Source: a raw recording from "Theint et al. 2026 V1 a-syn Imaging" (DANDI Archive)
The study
Thy1-jRGECO1a mice were injected in primary visual cortex (V1) with alpha-synuclein pre-formed fibrils, which seed aggregates, or a control solution, then imaged awake through a cranial window over the following months. The authors ask how cortical alpha-synuclein pathology affects spontaneous and visually evoked activity.

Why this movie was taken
It is one of many recordings, not chosen for what it shows, and may be uneventful. Mouse 285, awake and head-fixed, upper layers of V1, 1 month after injection; which injection is not stated. Two-photon imaging of jRGECO1a, a red calcium indicator that brightens when neurons and their processes fire; it does not report aggregates. Left: fluorescence. Right: dF/F of the same field against each pixel's 30th percentile, 0% black to +60% white; flickering grain is photon noise. Gratings drifting in one of 8 directions were shown to the opposite eye for 1 s, with 3 s gray between; onsets and directions are unknown. The clip covers 0 to 59.6 s, an excerpt of 600 of 1500 raw frames, 4 averaged per frame (about 0.4 s), rigidly aligned, smoothed, with fixed contrast. Motion in depth and bleaching are uncorrected. Pixels are 1.1 µm.

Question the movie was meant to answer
Which cells or processes, if any, change in fluorescence during grating viewing, when, and where?

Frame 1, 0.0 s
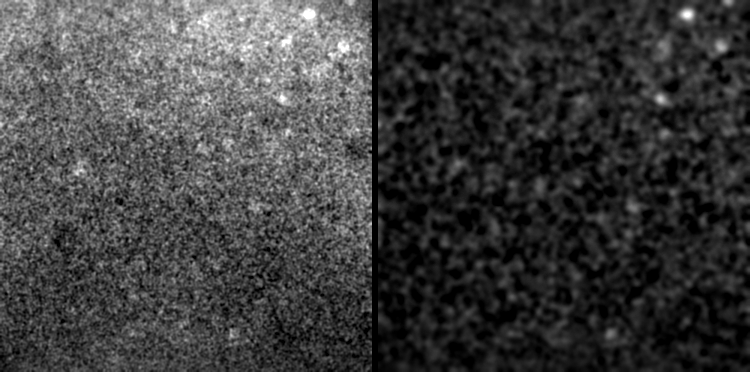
Upper-layer V1 circuits turn input from the eye, relayed through thalamus and layer 4, into sparse spiking. In other work, many mouse V1 neurons respond selectively to grating orientation or direction, so each 1 s grating should recruit only a subset, on top of spontaneous and movement- or arousal-related firing. Thy1 drives jRGECO1a mainly in excitatory pyramidal neurons. Spikes open voltage-gated calcium channels, calcium binds the sensor, and fluorescence rises quickly and then decays over hundreds of milliseconds, while dendrites and axons add a diffuse neuropil signal. Seeded alpha-synuclein aggregates could disturb synaptic release and excitability, but neither the aggregates nor the injection type can be read from this signal.

At the start, most of the tissue sits near its baseline, while a few scattered neurons or processes already hold raised calcium. Four or five compact spots stand out in dF/F, the strongest clustered where resting fluorescence is also highest, with fainter ones elsewhere. Their size, roughly 10–15 µm, suits small somata or thick dendrites cut in cross-section, but no nuclei or branches are resolved. Weak events would be hardest to detect in the dimmer tissue. One frame cannot separate visually evoked firing from spontaneous activity, or from a brief shift in depth.

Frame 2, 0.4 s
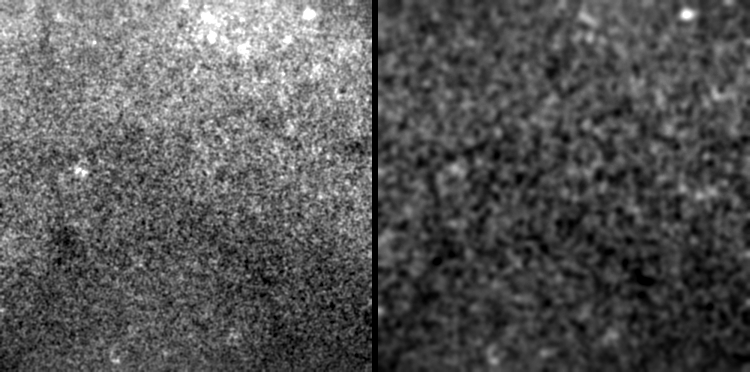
Fluorescence rises across nearly the whole tissue within 0.4 s, with average dF/F going from about 7% to 15%. A cluster of cell-sized structures in the best-lit tissue looks newly bright but is only faintly raised in dF/F, because those cells are bright at rest and brighten roughly in proportion to everything around them. Cell bodies and neuropil scaling up together, with dark vessel-like patches in the same places, does not suggest that a new layer of tissue came into focus. Shared neuropil input, from a grating or arousal, could produce it, and so could a change in illumination, detection or movement.

Against that background the strongest spot from 0.0 s stays high, as expected of a calcium elevation lasting two frames. Two of the weaker spots near it fade. In other Thy1-jRGECO1a lines the signal in V1 cells halves in 110–180 ms [PMC6181368], so a brief burst can be almost cleared within one 0.4 s frame, and these spots remain plausible firing neurons.

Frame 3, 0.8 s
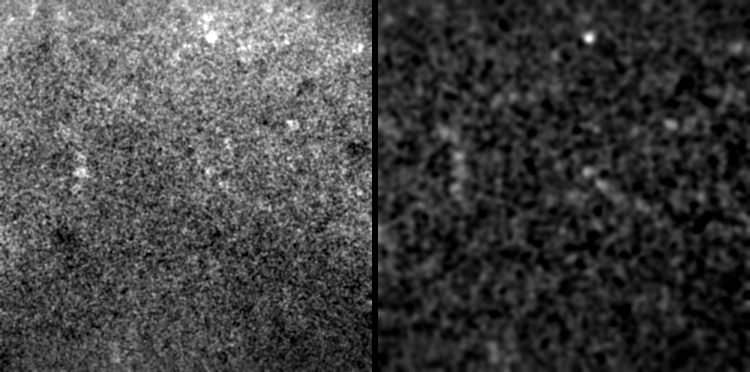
The field-wide elevation nearly halves within 0.4 s, to about 8% dF/F, while firing appears to pass from one cell to another. The strongest spot of the previous two frames disappears. That is compatible with calcium clearance, since jRGECO1a in Thy1 lines can lose most of a signal in 0.4 s [PMC6181368]. Cell bodies and vessel-like patches keep their positions and contrast, so neither a sideways slide nor a loss of focus is apparent.

One compact structure in the best-lit tissue now brightens strongly while its neighbours dim, which fits a calcium rise in a single soma. In the dimmer tissue two faint beaded rows tens of micrometres long appear, one passing a soma that is already bright at rest. They could be active dendrites or axons, or chance alignments of weak spots. Nothing at this point ties the changes to a grating.

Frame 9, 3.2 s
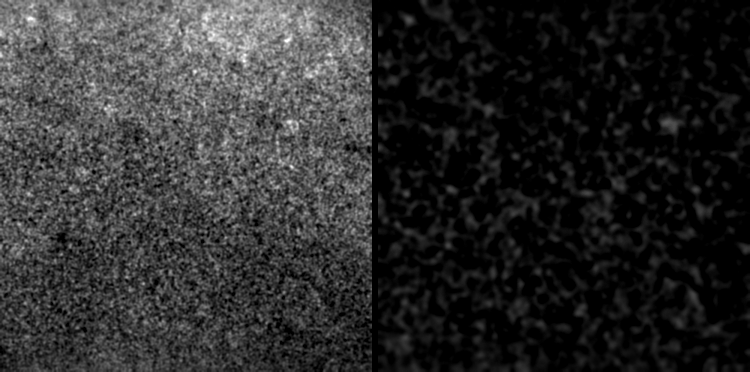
Network activity quiets over these 2.4 s. Average dF/F falls from about 6% at 1.2 s to about 2% at 3.2 s, with a slight rebound at 2.4 s, as neuropil calcium clears after shared input or the brightness of the whole field drifts down. The interval is short enough to lie within one 3 s gray period.

At 1.2 s the bright soma in the best-lit tissue is still raised, and two other cells, about 100 and 165 µm from it, are raised with it. All three have fallen by 1.6 s. Their near-simultaneous rise and quick loss fit brief firing followed by calcium clearance, which in this sensor can be nearly complete in one frame. The beaded rows fade by 1.2 s without spreading along their length.

Near the edge of the field, one side of a ring-shaped soma brightens at 2.0 s. Several other small rings, somata whose nuclei exclude the sensor, show little dF/F and are at resting calcium. One of them is faintly raised at 3.2 s.

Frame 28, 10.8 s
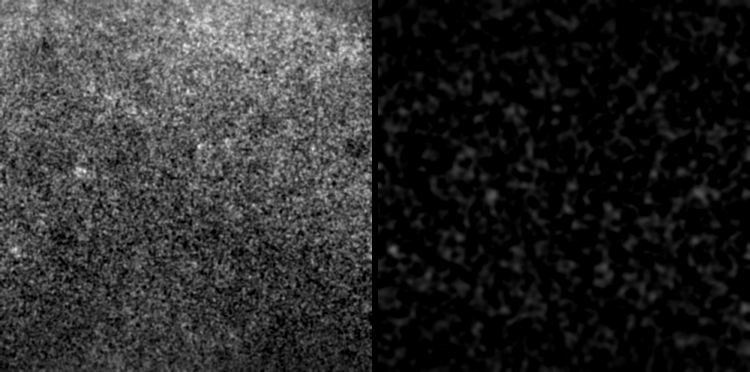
The cortex shows brief firing in single cells on top of uneven field-wide rises. One soma brightens alone at 3.6 s. At 4.4 s a ring-shaped soma about 30 µm from a dark, vessel-like patch in the dimmer tissue rises by about 40%, is still raised by about 30% at 4.8 s, and is nearly back by 5.6 s. That graded loss over successive frames fits calcium clearing after a burst. The strongest compact rise of the interval comes at 6.4 and 6.8 s, in a soma in the best-lit tissue, and a small soma in the dimmer tissue is raised at 6.0 and 10.4 s. The ring faintly raised at 3.2 s is near baseline at 4.4 s and raised again at 5.6 s, as expected of repeated firing.

Average dF/F is raised from 3.6 to 4.4 s, peaks at 5.2 s, and rises again at 8.0–8.8, 9.6 and 10.4 s, returning to 1–2% between the later peaks. These peaks do not all sit at one stage of the 4 s cycle, so stimulus locking cannot yet be judged. Another soma stays visible throughout with little dF/F and is simply bright at rest.

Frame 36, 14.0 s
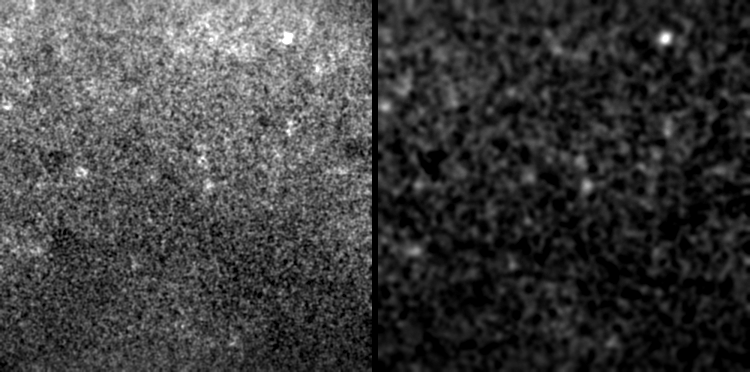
Several separate cells fire in an overlapping sequence as the tissue leaves a low point at 11.2 s. A soma in the best-lit tissue is raised from 12.4 to 13.2 s and gone by 13.6 s. A second, about 165 µm away in mid-field, builds step by step from 12.8 to 13.6 s, and a third, nearer the side, is raised at 12.8 and 13.2 s. These are the same three cells that were raised together around 1.2 s, three stimulus cycles earlier. Cells sharing a preferred grating, or shared spontaneous input, could bring them back together. Rises lasting two or three frames at fixed positions fit calcium transients.

A different soma in the best-lit tissue, about 85 µm from the first, is bright at 13.6 and 14.0 s, and another mid-field cell brightens at 14.0 s beside the one now fading. Average dF/F reaches about 7% at 13.2 s, dips at 13.6 s and returns at 14.0 s. The three-cell episode falls at the same early stage of the 4 s cycle as its predecessor, a first hint of stimulus locking, although the field-wide rises do not.

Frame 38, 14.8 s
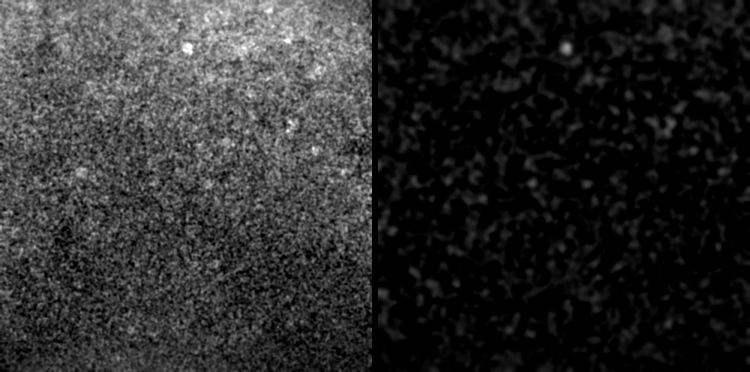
Firing passes quickly between single cells while the field-wide elevation ends: average dF/F is about 8% at 14.4 s and 2% by 14.8 s. jRGECO1a in Thy1 lines halves in 110–180 ms [PMC6181368], so calcium clearing from neuropil after shared input could give this drop, although a change in overall brightness is also possible. Cells and dark vessel-like patches keep their contrast, so there is no sign that the plane moved.

The soma bright at 14.0 s is largely lost by 14.4 s. A second, roughly 95 µm away and already visible at 14.0 s, then rises by more than 50% and is only faintly raised by 14.8 s, which fits a short burst and clearance. The mid-field cell that brightened at 14.0 s stays raised through 14.4 s before fading. A third cell in the best-lit tissue, weakly raised at 14.4 s, is the clearest source at 14.8 s even though its surroundings have dropped, which favours a real calcium rise there. The hand-over between sites is not evidence of activity spreading from one to the next.

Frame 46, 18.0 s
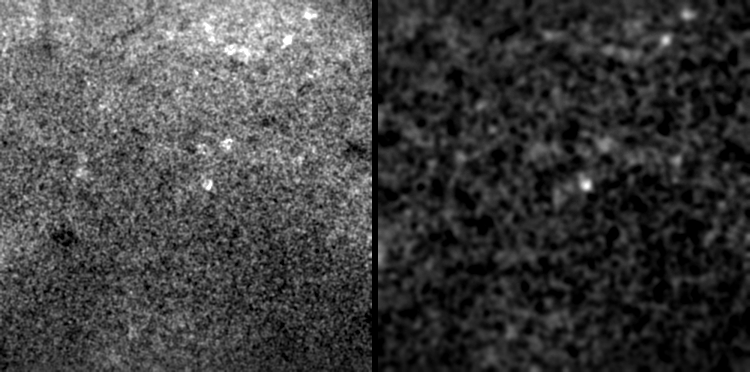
Activity remains brief and scattered, with individual cells raised for one to three frames. The soma first seen at 14.4 s holds its signal at 14.8 and 15.2 s and is lost by 15.6 s, a course that fits a short burst and calcium clearance. Neighbouring cells join at 15.2 s, and one of them outlasts it, staying raised at 15.6 s before fading by 16.0 s. Their different time courses suggest separate firing cells rather than one shared change of focus.

Modest dF/F returns across the field at 16.4 and 16.8 s, when one small structure stays raised in both frames. The whole field is near baseline again at 17.6 s. At 18.0 s dF/F rises to about 8%, and the strongest compact source is the same mid-field cell that was raised at 14.0 and 14.4 s, now by nearly 50%. Its return supports repeated firing of one neuron. Two cells in the best-lit tissue, also seen active before, are raised with it, while other bright structures there show little dF/F and are at their usual brightness.

The rise at 16.4 s fits the 4 s series counted from 0.4 s; that at 18.0 s does not.

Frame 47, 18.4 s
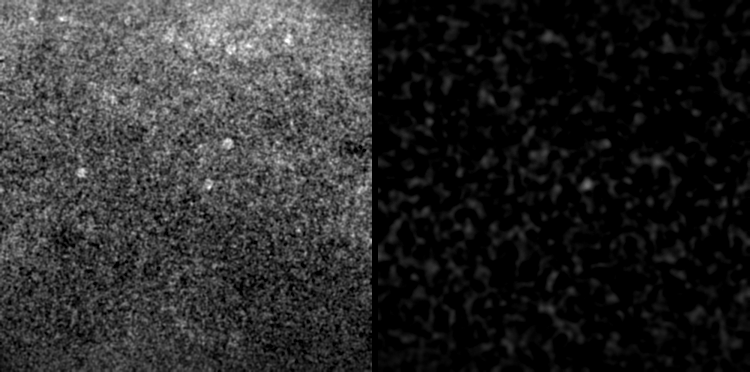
Most of the tissue drops to near its low baseline within 0.4 s, ending the modest elevation seen at 18.0 s; average dF/F goes from about 8% to 1.5%. Calcium clearance alone could manage this, because the signal in Thy1-jRGECO1a neurons can halve two or three times in one frame [PMC6181368]. A fall in overall brightness is the main alternative. Cell bodies lose contrast only in proportion to the field, so a loss of focus is not needed.

The mid-field cell loses part of its signal but remains the clearest source in dF/F, still raised by nearly 30%. A fall in steps while the surroundings empty fits calcium clearing after a burst and strengthens the case for firing there. Two other compact structures, probably small somata, stay visible with little dF/F and are near their resting brightness. Nothing ties this decline to a grating.

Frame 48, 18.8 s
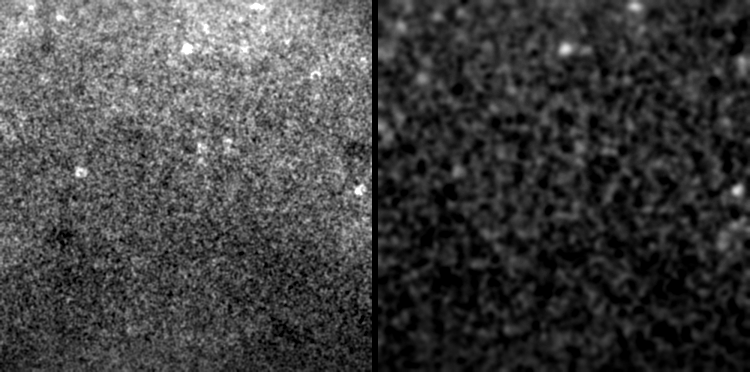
The modest dF/F elevation returns across most of the field within 0.4 s, directly after its equally fast fall. With a sensor this quick, shared neuropil input could switch the signal down and up between neighbouring frames, but so could a fluctuation in illumination, detection or movement. Cell bodies brighten in step with the neuropil and vessel-like patches keep their contrast, which argues against a new plane of tissue. A ring-shaped soma with little dF/F is near its usual resting brightness.

Three widely separated cells stand out above the shared rise: two in the best-lit tissue and one near the side of the field. The stronger of the two in the best-lit tissue is the same soma that was raised at 14.8 and 15.2 s, so it is probably firing again. Near-simultaneous firing is plausible for the others, with persistence still to be seen.

The mid-field cell has now fallen below detection even though its surroundings brighten, completing a decline over two frames as expected of calcium clearance.

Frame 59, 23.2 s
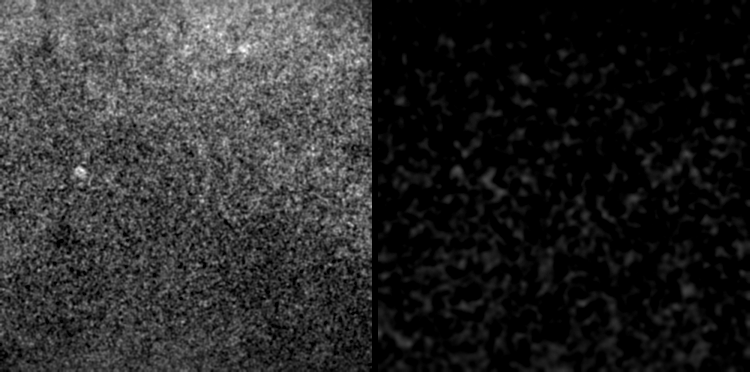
Single cells fire one after another while the field-wide signal rises and falls. The side cell seen at 18.8 s is still raised at 19.2 s, then fades. A ring-shaped soma on the far side of the tissue follows a clear transient, weak at 18.8 s, up nearly 50% at 19.2 s and weak again at 19.6 s. The mid-field cell that fired at 18.0 s is raised once more at 19.2 s. A cell at the field's edge lasts from 19.6 to 20.0 s, a mid-field soma rises by about 45% at 20.8 s, and another, about 90 µm from it, brightens at 21.6 s. A cell near the side stays raised for four frames, from 21.6 to 22.8 s. Such courses, differing from cell to cell, fit calcium transients better than one shared movement.

Average dF/F falls to 4% at 19.6 s, is raised at 20.4–20.8 s (8–9%), falls to 3% at 21.6 s, is raised at 22.0–22.4 s and low at 23.2 s. The rise at 20.4 s fits the 4 s series; the one at 22.0 s does not, so spontaneous or arousal-related input, or brightness fluctuation, must add to any grating response. By 23.2 s cells in the best-lit tissue have dimmed roughly as much as the field, without clear blurring. One soma, visible throughout with little dF/F, is simply bright at rest.

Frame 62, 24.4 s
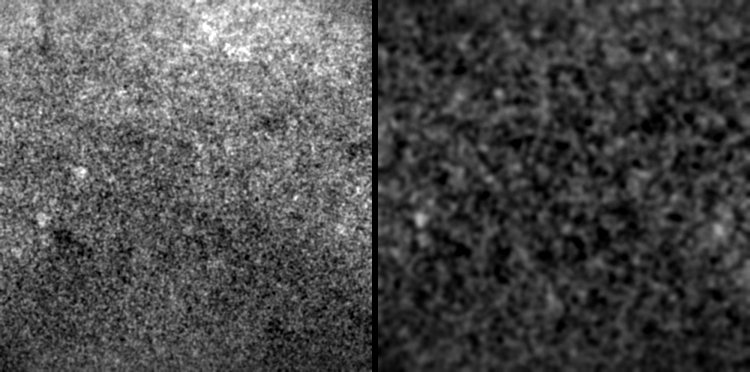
A strong field-wide rise builds as cortical firing in single cells stays brief. From its very low level at 23.2 s, average dF/F rises to about 6% at 23.6 s, dips at 24.0 s and reaches about 11% at 24.4 s. That peak fits the 4 s series, as did 16.4 and 20.4 s, so a grating could be driving shared neuropil input. The cells keep their contrast at the peak, so the rise does not look like a change of focus.

The strongest compact source at 23.6 s, a soma raised by about 40%, is lost by 24.0 s, as a short burst would allow. Its weaker neighbour is dimmer at 24.0 s and gone by 24.4 s. At 24.4 s two cells far apart near opposite sides of the field stand out. One is the ring-shaped soma close to the vessel-like patch that fired at 4.4 s and was weakly raised at 12.4 s. All three episodes begin at the same stage of the 4 s cycle, which makes this cell a candidate for a grating-driven neuron. The soma bright at rest stays visible with little dF/F.

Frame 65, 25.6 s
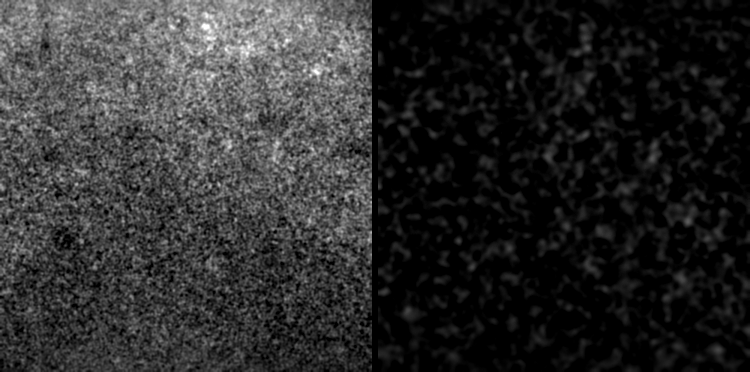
Three separate cells become active together at 24.8 s while the field-wide elevation is still high: one in the best-lit tissue, one to its side and a weaker one in mid-field, 100–165 µm apart. The same three were raised together around 0.8–1.2 s and 12.4–13.6 s. Their third joint appearance, again early in the 4 s cycle and again 12 s later, suggests neurons responding to a shared input, probably a grating they prefer. Directions are unknown, so tuning cannot be tested. The side cell is lost by 25.2 s, and the other two fade without vanishing, as calcium clears at different rates. A neighbour of the best-lit cell stays bright and gains dF/F at 25.2 s, compatible with brief firing.

Both sources from 24.4 s are gone by 24.8 s, within the time this sensor needs after a short burst. Average dF/F stays near 10% through 25.2 s and falls to 2% by 25.6 s. Neuropil clearance or a drop in overall brightness could explain that step. Cell bodies, including the soma bright at rest, remain visible at 25.6 s, so the plane has not obviously changed.

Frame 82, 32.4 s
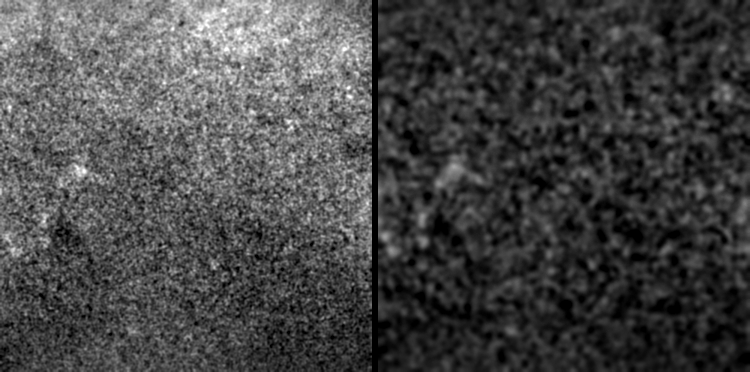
Cells keep firing briefly while the neuropil passes through several rises. The clearest event comes early: a soma in the best-lit tissue, the one active at 6.4 and 13.6 s, is raised at 26.0 and most strongly at 26.4 s, when a second soma in the dimmest tissue rises by about 45%. Both have gone by 26.8 s. Two sources at the field's edge at 30.0 s fade by 30.4 s.

Average dF/F is about 6% at 26.4 s, falls to 2% at 27.2 s, rises modestly to 5% at 28.4 s and 6% at 30.0 s, nearly empties at 30.8 s, and climbs to about 10% at 32.4 s. The rises at 28.4 and 32.4 s fit the 4 s series; those at 26.4 and 30.0 s do not. Grating-driven input is therefore plausible for some of the rises, mixed with spontaneous or arousal-related change.

At 32.4 s a patch of tissue around the soma that is bright at rest, and toward the vessel-like patch, is raised slightly above the rest of the field. Its core was visible at the same place in earlier frames with little dF/F, so a small local calcium rise in the cell or neighbouring processes is possible, but it barely exceeds the shared rise.

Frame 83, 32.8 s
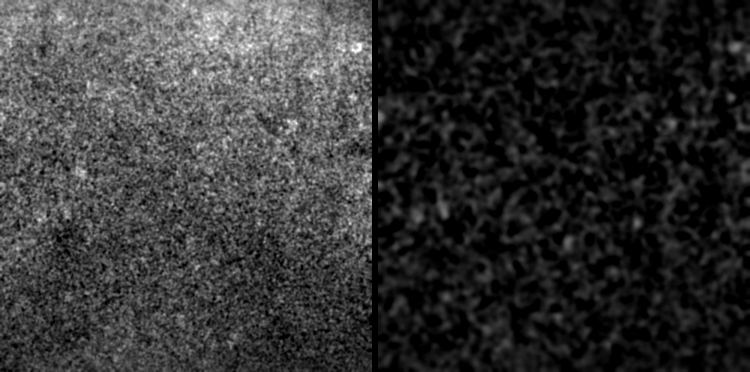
The field-wide rise of 32.4 s more than halves within 0.4 s, to about 4% dF/F, leaving the tissue moderately rather than fully quiet. This is within what calcium clearance can do in Thy1-jRGECO1a neurons, although a drop in overall brightness could contribute. The vessel-like patch keeps its contrast.

The local elevation around the soma that is bright at rest disappears, while the soma itself stays visible. A small calcium rise could clear in this time, but the event was too weak to be confident of. A ring-shaped soma at the edge of the best-lit tissue is weakly raised, and so is a small structure near the vessel-like patch beside a short process, both too faint to call firing. One frame cannot show whether the fall follows the end of a grating.

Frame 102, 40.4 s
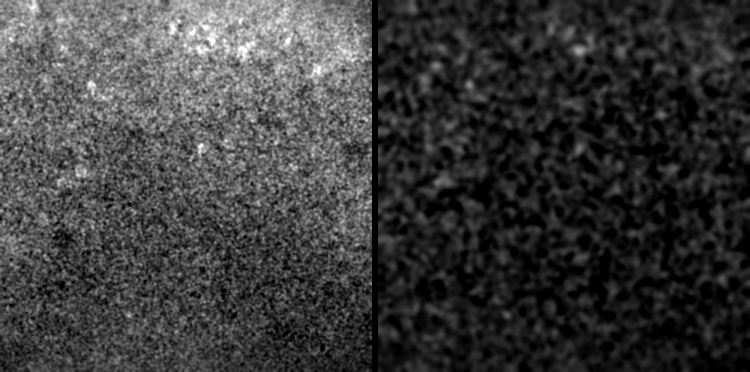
Although the field-wide signal stays low for several seconds, single cells fire clearly. At 35.6 s the soma in the best-lit tissue that was active at 26.4 s rises by about 30% and is still raised at 36.0 s, with two other cells weaker beside it in time. At 36.4 s the ring-shaped soma close to the vessel-like patch rises by about 45% and is lower but still raised at 36.8 s. It also fired at 4.4 and 24.4 s, all at the same stage of the 4 s cycle, so it is the best single-cell candidate so far for a grating response.

Average dF/F rises to 5–7% from 37.2 to 38.0 s, empties by 38.8 s and climbs again to 6–7% at 40.4 s; the peak at 40.4 s fits the 4 s series. At 38.0 s several mid-field cells are raised, and all but one have faded by 38.4 s. At 40.0 s a mid-field soma that was active at 20.8 s rises by nearly 45%, with two small cells in the best-lit tissue. At 40.4 s much of the best-lit cluster looks bright, but most of it shows little dF/F and is bright at rest; one compact source there is raised.

The same cells reappear at fixed positions with different partners, which fits separate calcium transients better than repeated passages through focus.

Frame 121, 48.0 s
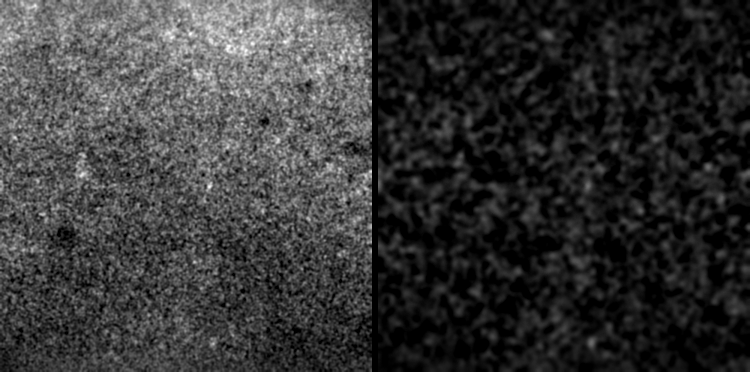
Cortical activity stays sparse, with short rises of the whole field. The source from 40.4 s is no longer prominent at 41.6 s, when a few other cells are modestly raised; none persists at 42.8 s. Average dF/F is about 1% at 42.8 and 43.2 s. Cells in the best-lit tissue lose slightly more contrast than the field does, so a brief movement in depth may add to a quiet period here. dF/F then jumps to 8% for a single frame at 43.6 s and is back to 3% at 44.0 s, a change fast enough that a brightness fluctuation is as likely as shared input.

A mid-field soma, one of the three cells that fired together at 24.8 s, is raised at 45.2 s. At 45.6 s a ring-shaped soma in the dimmer tissue rises selectively by about 30% and is still raised at 46.0 s. It lies about 15 µm from the soma that is bright at rest and was itself active at 6.0 and 10.4 s, so repeated firing is likely. At 46.8 s an elongated source, perhaps a dendrite, brightens and fades.

The field-wide rise begins by 47.6 s, before 48.0 s, so it leads the 4 s series slightly.

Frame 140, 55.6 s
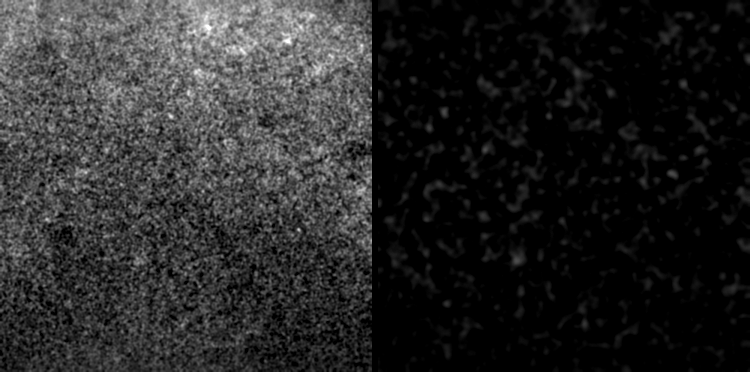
Cortical activity peaks at 50.4–50.8 s and continues in weaker bursts. At 48.4 s a soma near the field's edge rises by about 35% during a field-wide rise to 7%. dF/F is low at 49.2 s and reaches 8–9% at 50.4 and 50.8 s. Then a group of neighbouring cells in the dimmer tissue fires: the ring-shaped soma close to the vessel-like patch at 50.4 s, a second cell about 45 µm away at 50.4 and 50.8 s, and a third beside that one, next to the soma that is bright at rest. The third rises by nearly 60% at 50.8 s and is still up by about 40% at 51.2 s, when the rest of the field has already fallen. That persistence while the surroundings drop is hard to explain by movement and makes it one of the clearest calcium transients so far.

Later, single cells are raised at 52.4 s, at 54.0 s and at 54.8 s, the last two by about 35–40%, and average dF/F climbs to 5–6% at 53.6 and 54.8 s before reaching 1% at 55.6 s. The 50.4 s rise falls about half a cycle away from the 4 s series, and only a weak rise follows at 52.4 s, so not all activity follows the gratings; spontaneous or arousal-related firing probably contributes.

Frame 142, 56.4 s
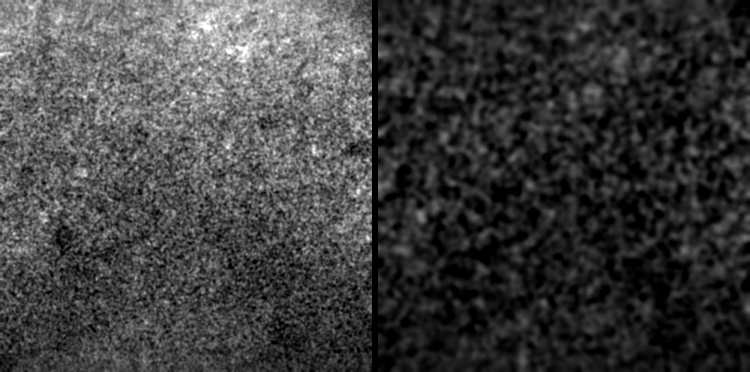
Cortical activity goes from its low baseline to a modest, nearly field-wide rise: average dF/F is below 1% at 56.0 s and about 7% at 56.4 s. Shared neuropil input can rise this fast, and the timing fits the 4 s series counted from 0.4 s, although 50.4 s did not. Cell bodies brighten in proportion to the tissue around them, so a change of plane is not apparent; a change in overall brightness remains possible.

At 56.0 s a small ring-shaped soma is raised by nearly 30% while its surroundings are low. The same soma was active at 23.6 and 41.6 s, so this is probably another brief burst. It falls back by 56.4 s even as the surrounding tissue brightens, which calcium clearance in one frame allows. The soft patches raised at 56.4 s are too diffuse to assign to single somata and probably include neuropil.

